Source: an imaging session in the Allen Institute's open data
# Somatostatin cells in visual cortex answer pictures more strongly after the mouse has acted

A mouse watches the same photograph flash again and again, sees it change, licks, and gets a drop of water. The decision is over. Yet this is when the somatostatin (Sst) inhibitory cells of its visual cortex respond most to the pictures. In the session described here, their responses climbed from a lull to nearly twice their usual size after each reward. Even a fruitless lick, which the working mouse made about every four seconds, was followed by a larger response.

That runs against the simplest account of these cells, in which arousal switches them off so that the cortex can respond more freely. Here arousal and Sst activity rose together. Pictures determined which cells responded, and the animal's state scaled the response. Five cells followed a different rule: pictures suppressed them, and they became active when the screen was empty.

## The circuit and the experiment

Other work has established the basic wiring (reviewed by Yavorska and Wehr, 2016). Sst cells in the upper cortical layers pool excitation from surrounding pyramidal cells and return inhibition to their dendrites. Their excitatory synapses facilitate, growing stronger during sustained firing. They are inhibited by interneurons that contain vasoactive intestinal peptide (VIP), which become active with movement and arousal.

This Allen Institute recording followed Sst cells in one adult female mouse, in primary visual cortex (V1) and the neighbouring lateromedial area (LM). Seven planes, 75 to 300 micrometres deep, were imaged about eleven times a second. They held 81 cells, 33 in V1 and 48 in LM, leaving aside seven apparent copies or branches of other cells. Activity here means the fluorescence of a calcium indicator, as a percentage above its resting level. A flash response is the rise from just before a picture to 0.1–0.4 seconds after its onset.

For an hour, one of eight photographs appeared for a quarter of a second every three quarters of a second. Licking after the picture changed earned water, and licking too early postponed the change. The mouse knew these pictures from 65 earlier sessions, but this was the first session in which flashes were occasionally left out. Five minutes of blank grey screen came before and after the task, and a 30-second film, shown ten times, ended the session.

The mouse hardly ran. In the first 47 minutes it caught 66 of 110 changes, typically within 0.39 seconds, and it also licked at 4 of 17 sham changes. Then it stopped working and let the last 71 changes pass. Flashes clearly excited 64 of the 81 cells, called picture-driven cells below. Five were the suppressed cells, and the other twelve responded weakly or in other ways.

## After a reward, responses are nearly twice their usual size

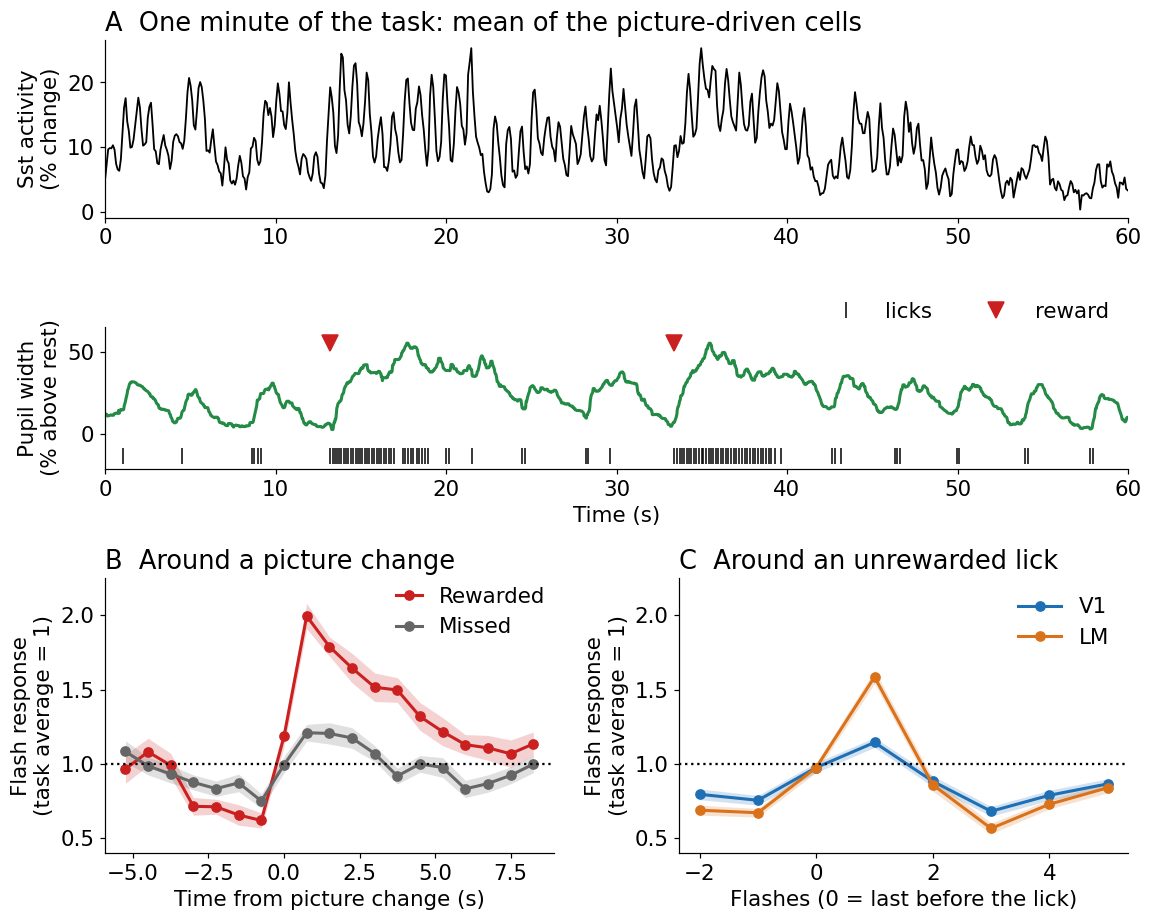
*Sst responses dip before rewarded changes and licks, and rise after them. Each small peak in A is the response to one flash. Shading in all figures shows the standard error.*

After a rewarded change, the picture-driven cells responded 2.7 times as strongly to the next three flashes as to the three before the change (95% confidence interval 2.3 to 3.1, allowing for which picture was shown). The increase was individually significant in 51 of the 64 cells, and no cell showed a significant decrease. It appeared in every plane, averaging 2.3-fold in V1 and 3.1-fold in LM. The response peaked on the first flash after the change flash and was back near the task average by about six seconds.

Only part of that rise goes with the reward. Changes came during pauses in licking, when responses had sunk to two-thirds of the task average, so the rewarded responses were 1.8 times that average. Responses also rose 1.5-fold after missed changes and 1.2-fold after sham ones. Compared directly, they were about 50% larger after rewarded changes than after missed ones.

The cells were mainly amplifying their visual input. Compared with quiet periods, a cell's response to its best picture grew by 10 percentage points, and the response to its worst by fewer than 2. In proportion the weak responses gained more, so tuning broadened somewhat. On the ten occasions when a flash was omitted just after a reward, activity fell in its place.

Running does not explain this, because the increase was 2.4-fold on the 28 rewarded trials in which the wheel barely moved. It was 2.8-fold on the trials with the smallest shifts of gaze. It was 2.3-fold on the trials with the least brain movement, against 3.2-fold on the rest, so movement may add something but cannot account for it. The surrounding mesh of labelled fibres showed a twofold increase, but removing more or less of its glow from the cells made almost no difference.

The result has a precedent. Running increases Sst activity during visual stimulation, although it does little to most of these cells in darkness (Pakan and colleagues, 2016; see also Dipoppa and colleagues, 2018). This session shows a similar dependence in a nearly stationary animal. Reward is known to recruit VIP cells across the cortex (Szadai and colleagues, 2022), which on its own should quieten Sst cells. One possibility is that stronger drive from pyramidal cells, perhaps helped by acetylcholine acting on the Sst cells themselves, outweighs that inhibition. Neither input was recorded, and water, licking and excitement arrived together.

## Fruitless licks come with a smaller pulse, strongest in LM

Between rewards the mouse kept trying its luck. It made 370 isolated, unrewarded bouts, typically of two licks, a median of 4.1 seconds apart. The pupil widened by about 13% with each, so that for long stretches it rose and fell in time with this habit.

The Sst cells followed the same rhythm. Their response to the first flash after a lick was 2.3 times that in the preceding lull in LM and 1.5 times in V1, or 1.6 and 1.1 times the task average. The picture had not changed and no water had come. The rise began slightly before the lick, and two flashes after its peak it was gone. The three upper LM planes showed it most, while the deepest behaved like V1.

Part of this pulse needed no picture. When the mouse licked at the blank screen, activity rose by about 6 percentage points in LM and 2 in V1. Discounting slow rises of that kind, the flash-locked response still grew 1.5-fold in LM and 1.3-fold in V1. Licks therefore came with both added activity and amplified vision.

Pupil size was the best single guide to these fluctuations. Responses were twice as large in the fifth of flashes with the widest pupil as in the fifth with the narrowest. The pupil's course over the surrounding seconds predicted 29% of the flash-to-flash variation in the cells' average response, compared with 18% for licking and 14% for wheel movement. The cells changed 0.2 to 0.8 seconds ahead of the pupil, depending on the measure, so extra light entering the eye is an unlikely cause.

Pupil dilations are known to track noradrenaline and acetylcholine input to cortex (Reimer and colleagues, 2016), and a shared signal of this kind probably moves both the pupil and the cells. When the mouse was neither licking nor moving, the pupil varied less and the difference between wide and narrow pupils shrank to about 1.35-fold. Pupil and picture change together predicted a 2.3-fold increase after rewards, most of the observed 2.7. Any effect of action beyond arousal appears small.

## A new picture raises the response for several seconds

Missed changes show what a new picture does without a reward. On 99 of them the mouse did not lick for three seconds, and on average the pupil did not widen. The first flash of the new picture evoked a response 21% larger than the preceding repeats. The second flash evoked a further 14% (confidence interval 1 to 26%). Responses then sank back over about five seconds, probably as the cells' inputs adapted to the new picture.

The delayed peak was not a general rule. It appeared only after the mouse had stopped working. On the 30 earlier misses, the response jumped by about 45% on the first flash and grew no further. The surrounding mesh of fibres peaked on the first flash in both periods, about 70% above its earlier response. A prompt signal of change was therefore present in this circuit, though weaker in the cell bodies.

The cells did not reveal whether the mouse would react: in the first 0.2 seconds, their summed response was indistinguishable between caught and missed changes. They were somewhat quieter before caught changes, but that difference vanished once time in the session and time since the last reward were allowed for.

## Five cells are active in the gaps

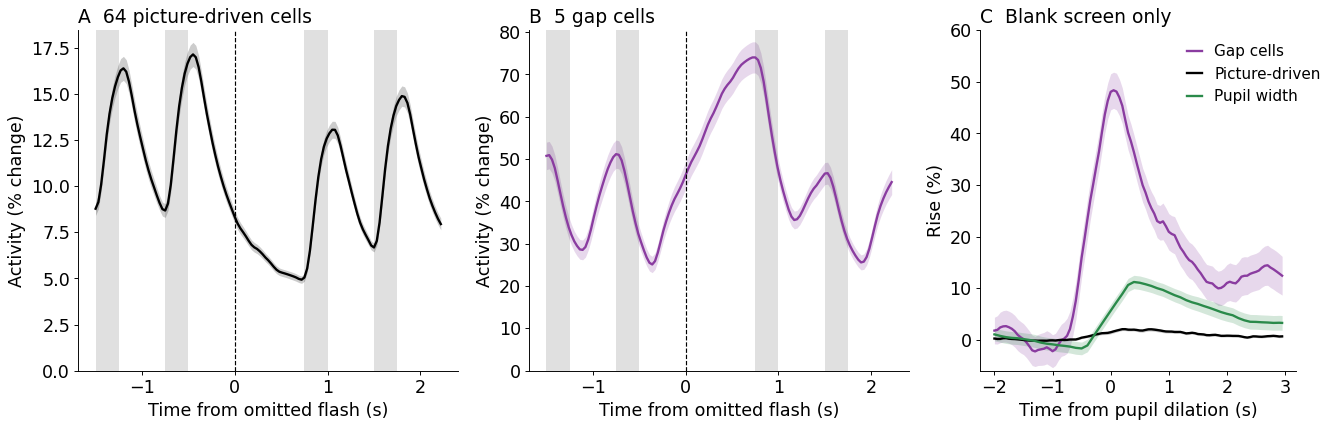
*Two opposite responses to a missing picture. Grey bars mark flashes, and the dashed line marks the omitted one. Panel C shows spontaneous pupil dilations with no pictures on the screen.*

When a flash was omitted, as happened 168 times, most Sst cells simply wound down. Activity fell significantly in 51 of the 64 picture-driven cells and rose slightly in one. The next picture evoked a rise of ordinary size, 1.01 times the one before the omission. These cells showed no sign of having expected the missing flash.

Five cells, three in V1 and two in LM, did the reverse. All eight pictures suppressed them. They began to recover about 0.4 seconds after each picture's onset and climbed until the next picture cut them off. When that picture failed to come, four of these gap cells kept climbing, to 1.6 to 2.3 times their level at the end of a normal gap. Three of the twelve remaining cells also rose weakly.

This looks like anticipation, but release from suppression could explain most of it. The climb passed through the time of the missing flash without a bend. It was about as large for the first twenty omissions the mouse ever met as for later ones. The gap cells were also active during minutes of blank screen, when no picture was due. One observation leaves room for a rebound or an expectation: during omissions the four cells exceeded their average blank-screen level.

On an empty screen, gap cells followed arousal. Their joint activity correlated with pupil size at about 0.6 and led it by half a second. During spontaneous dilations without licking or running they rose by an average of 43 percentage points, though the five ranged from 4 to 100 and the weakest two faded during the session, probably as the focus drifted. Picture-driven cells also tracked these dilations, but rose by only about 1 point. After rewards, gap activity doubled. The two groups therefore alternated within each flash cycle while rising and falling together over seconds.

Suppression by familiar pictures and ramping during omissions are the known signature of VIP cells in this task (Garrett and colleagues, 2020). Finding that signature in an Sst-labelled population is a surprise. The gap cells could be an Sst subtype that receives strong arousal input and is inhibited during vision. They could also be other interneurons labelled by mistake, although the known strays in this mouse line are fast-spiking cells, not VIP cells (Hu and colleagues, 2013). Activity alone cannot decide between these.

## Sst cells carry the identity of the picture

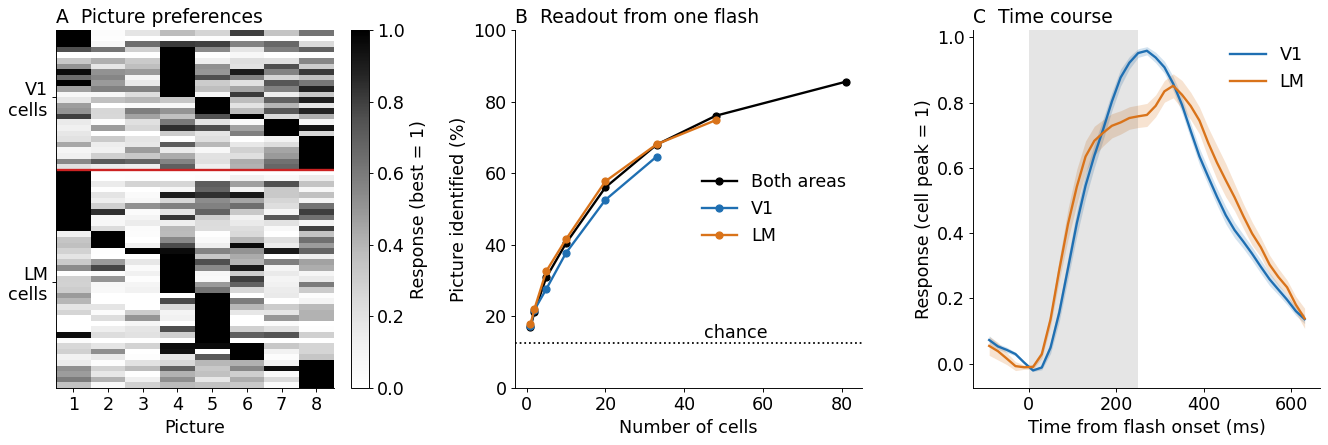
*Picture preferences of the 64 picture-driven cells, accuracy of reading out the picture from randomly chosen cells, and the average response in each area. The grey bar in C marks the flash.*

Cells that pool many inputs might be expected to respond to everything alike. These did not. All 64 picture-driven cells distinguished among the pictures, and half of them exceeded half their best response for only one or two of the eight. Different cells preferred different pictures.

From a single flash, one cell identified the picture 17% of the time on held-out trials, where chance is 12.5%. Ten cells reached 40%, twenty reached 56%, and all 81 reached 86%. At equal numbers V1 and LM did about equally well, 65% and 68% with 33 cells. Pupil, gaze, licking and running together managed only 13%.

This code was clearer after rewards: accuracy was 97% then, against 82% in quiet periods with a small pupil. But the code did not depend on doing the task. It was 87% accurate after the mouse had given up. While the mouse was still working, the cells identified the new picture on nearly nine in ten changes, whether caught or missed. Almost all misses came in the second half of the task, and they probably reflect fading motivation more than failed vision.

Each Sst cell probably inherits its preferences from a limited patch of pyramidal cells. The mesh of fibres around the cells identified pictures almost as well, at 83%, but the cells still reached 74% without the signal they shared with it. Much of the selectivity may reflect where each photograph places its contrast in the visual field.

## Some LM cells rise again when the picture disappears

Responses began roughly 50 milliseconds after a picture appeared. Most cells reached half their peak between 70 and 190 milliseconds, in an order that was almost identical in separate halves of the trials (rank correlation 0.96). The median was 121 milliseconds in V1 and 94 in LM. That difference is too small for this imaging speed to establish that LM leads, and one LM plane was as slow as any in V1.

The clearer difference came at the end of the flash. V1 cells rose to a single peak at about 270 milliseconds and then declined. LM cells, on average, levelled off and rose again to a peak at 330 milliseconds, some 80 milliseconds after the picture vanished. This late rise was reliable in 12 of 39 picture-driven LM cells, spread over all four depths, and in none of the 25 in V1. It persisted after the mouse stopped licking.

These LM cells probably draw on excitatory cells that signal both the appearance and the disappearance of a picture, although flashes of one fixed length cannot exclude a delayed response to onset. With one site per area, this and the other differences between V1 and LM could belong to these two patches of cortex and not to the areas as a whole.

## A film drives the cells far harder than the task

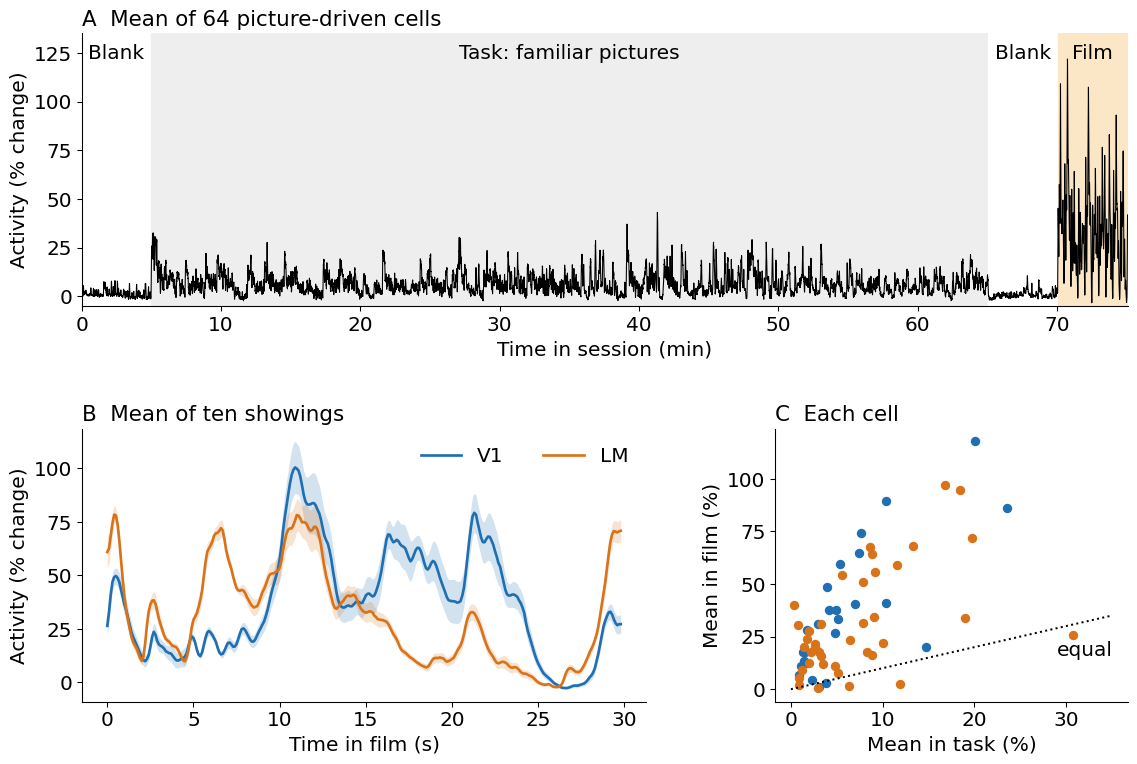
*The film dwarfs the task. Activity is measured here from its typical level on the blank screen. Blue is V1 and orange is LM.*

The final five minutes put everything else in proportion. Picture-driven cells averaged about 1% above rest on the blank screen, 7% during the task, 14% just after rewards and 34% during the film. Fifty-eight of the 64 were more active in the film than in the task, the median cell by a factor of six. All five gap cells were less active than on the preceding blank screen.

The mouse was aroused during the film and sometimes ran, but that accounts for only part of the difference. At matched pupil size and with the wheel nearly still, activity was 26% in the film, 8% in the task and 1% on the blank screen. Running in front of the blank screen produced only 4%. The cells were following the film's content, repeating their time courses with a median correlation of 0.60 between single showings. Cells in the same area tended to prefer the same scenes, with correlations of 0.40 in V1 and 0.33 in LM, against 0.13 between areas.

The film never left the screen, whereas pictures filled only a third of the task's time. Continuous, moving input is also what facilitating synapses should favour. Calcium accumulates during sustained firing, so a sixfold difference in fluorescence need not mean six times as many spikes. The film also differed from the heavily rehearsed pictures in content and probably in familiarity. Whatever the mix of causes, the task used only a small part of these cells' range.

## What this suggests

In this one mouse, most Sst cells gave a picture-specific response whose size rose and fell every few seconds with the arousal that accompanied the animal's actions. A small minority carried arousal signals in the intervals when the majority were quiet. If their output follows their calcium, pyramidal dendrites receive unusually strong flash-evoked inhibition during the seconds in which the mouse drinks. That inhibition might simply keep pace with a more excitable cortex, or it might limit which synapses change after a reward. Telling these apart would require recording the pyramidal cells alongside.

